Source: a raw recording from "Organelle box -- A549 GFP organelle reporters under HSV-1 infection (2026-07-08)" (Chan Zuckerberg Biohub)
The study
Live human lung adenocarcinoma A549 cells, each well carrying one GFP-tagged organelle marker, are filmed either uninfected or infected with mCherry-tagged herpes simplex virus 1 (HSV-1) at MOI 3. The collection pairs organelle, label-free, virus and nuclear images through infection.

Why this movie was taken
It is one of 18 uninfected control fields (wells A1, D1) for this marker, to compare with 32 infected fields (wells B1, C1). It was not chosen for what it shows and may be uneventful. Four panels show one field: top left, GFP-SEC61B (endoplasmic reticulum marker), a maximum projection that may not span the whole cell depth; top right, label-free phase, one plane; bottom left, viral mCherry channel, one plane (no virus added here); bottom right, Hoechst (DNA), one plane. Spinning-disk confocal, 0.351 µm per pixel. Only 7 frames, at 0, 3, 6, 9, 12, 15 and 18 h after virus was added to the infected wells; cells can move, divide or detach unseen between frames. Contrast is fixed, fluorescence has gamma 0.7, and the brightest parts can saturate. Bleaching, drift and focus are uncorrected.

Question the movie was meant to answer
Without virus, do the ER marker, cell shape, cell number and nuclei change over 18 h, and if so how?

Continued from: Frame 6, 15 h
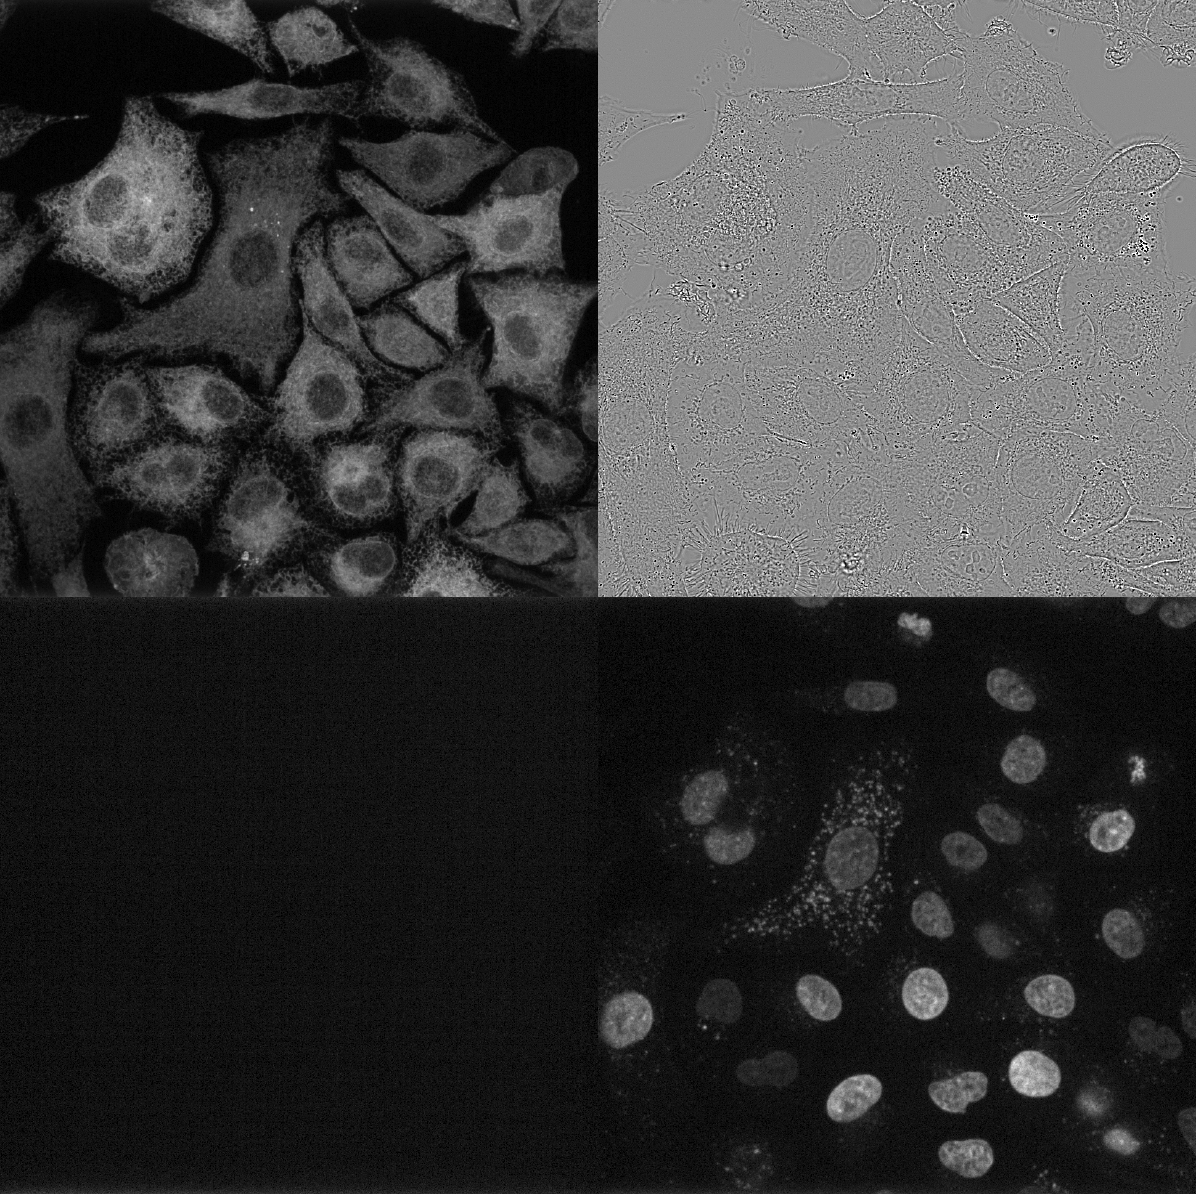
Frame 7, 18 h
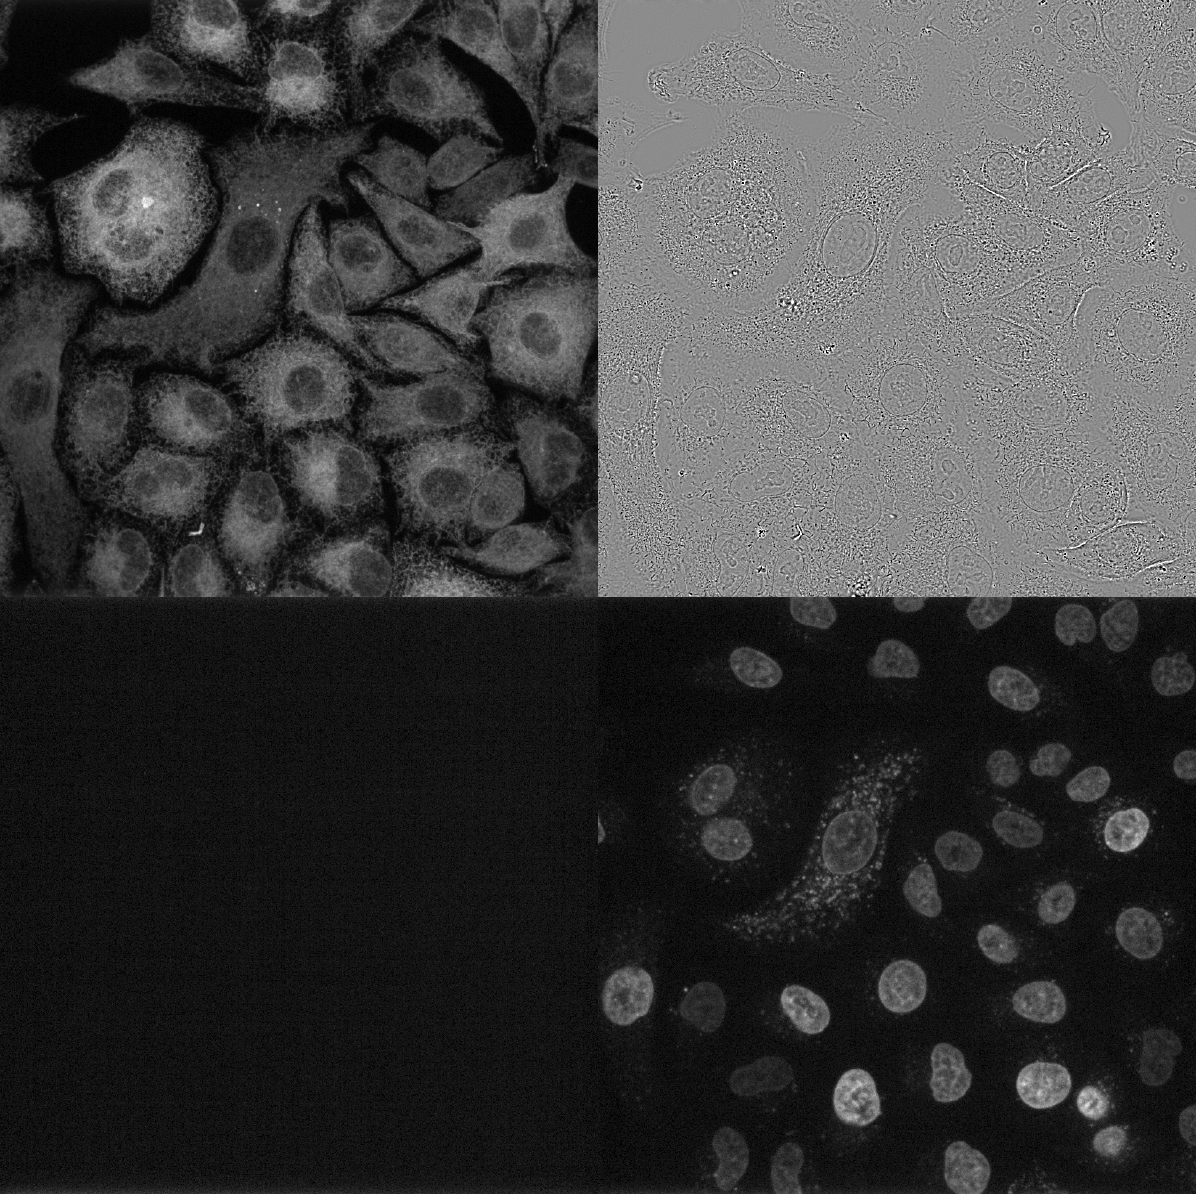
The divisions under way at 15 h have apparently finished, and the uninfected cells are re-forming an interphase ER. The rounded lower-left cell has given way to two flat neighbours with dim, irregular nuclei and a dense SEC61B mass to one side of each, which supports mitosis over death. The cell with condensed DNA at the top is also gone; a cell with a notched nucleus nearby and another at the edge could be its daughters. Beside the cluster, the bar-like DNA plate and a large neighbouring nucleus are replaced by four smaller nuclei, one of them cut by the right edge. Two of these cells lie side by side in the neighbour's place, and the other two flank the plate's site and share that cell's dim SEC61B, so both cells probably divided. One of the earlier daughters keeps its elongated nucleus; its waist is shallower, but SEC61B still dips between two lobes, so post-mitotic reshaping is slow or incomplete there.

Crowding accompanies these divisions: cells now cover more than 80% of the field. The large curved cell has narrowed, while a spindle cell crawls into open space behind a ruffled front. The binucleate cell rounds its outline and gains a bright SEC61B spot between its nuclei, perhaps a local membrane stack or reporter aggregate. Other interphase ER stays reticular without general collapse, and viral signal remains at background.

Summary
SEC61B tracks the continuous membrane of the ER and nuclear envelope, which these uninfected A549 cells reshape as they crawl, spread and divide. At 0 h, flat cells hold a peripheral mesh around dense perinuclear ER, while compact cells look more uniform because their membranes overlap in projection. One rounded cell is probably already in mitosis and is replaced by flat cells by 3 h. From 3 to 9 h, cells retract processes, move behind ruffled fronts and fill gaps. The large curved cell repositions its nucleus, and the binucleate cell remains binucleate. A nucleus crossed by SEC61B lines at 9 h probably carries envelope folds, which fade by 12 h; the cell then probably divides before 15 h.

Mitosis is most evident from 12 h: chromosomes condense, cells round up and small, blebbing daughters appear. By 15 h those daughters have flattened and regained interphase nuclei and lacy ER, while other cells condense their DNA or round up. By 18 h apparent daughters occupy those sites and the layer is crowded. ER organisation thus recovers within one or two sampling intervals, although its intermediate stages were missed.

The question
The movie answers partly. Interphase cells keep reticular ER at every time, without general collapse. Mean SEC61B signal within cells falls by about a quarter, and by about a fifth in two other uninfected fields. Cells spread meanwhile, so signal per visible nucleus is nearly unchanged here: thinning may explain the fall, though bleaching and new synthesis could offset each other. Cell cover rises from about 40% to over 80%, and visible nuclei from about 26 to about 41, with divisions supported through the movie, but migration across the edges prevents a growth rate. One infected field instead fell from 61% to 36% cover with no gain in nuclei. Most nuclei stay oval; bent and lobed ones occur at 0 h and round up without division, while others follow mitosis. Nuclear Hoechst dims unevenly. Viral signal remains at background. One field, 3 h gaps and single-plane Hoechst leave individual lineages and unseen deaths unresolved.

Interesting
1. Several recent or probable daughters pair a notched or lobed nucleus with dense ER on one side (15–18 h; similar cells at 3 h). The Golgi is compact near the centrosome in G1 in other human cells (PMC7290758), so this pair may organise the pocket. Pattern: moderate confidence; cause: speculative. Image centrosome, Golgi and SEC61B every few minutes in 3D, with brief microtubule depolymerisation.

2. Without dividing, both nuclei of the binucleate cell lose about 60% of their Hoechst signal over 18 h and one very bright nucleus loses about 70%, while the large curved cell's already dim nucleus loses only about a fifth. Its cytoplasmic specks multiply and brighten until about 12 h. Uniform bleaching alone would not give such unequal losses. A549 cultures include a dye-excluding side population with raised ABCG2 transcripts (PMC2234429), so efflux may differ between cells, with lysosomal trapping. Unequal loss: moderate confidence, since focus can contribute; mechanism: low. Test with lysosome and mitochondrial DNA markers, ABCG2 inhibition and DNA staining after fixation.

3. The binucleate cell's bright SEC61B spots come and go: largest at 0 h, smaller at 3–6 h, larger again and beside one nucleus at 9 h, absent at 12 h, faint at 15 h, large again at 18 h. They could be reversible ER stacks, aggregates or material moving out of the projected depth. Recurrence: moderate confidence; identity: low. Use dense z-stacks, photobleaching recovery and correlative electron microscopy, comparing reporter levels.

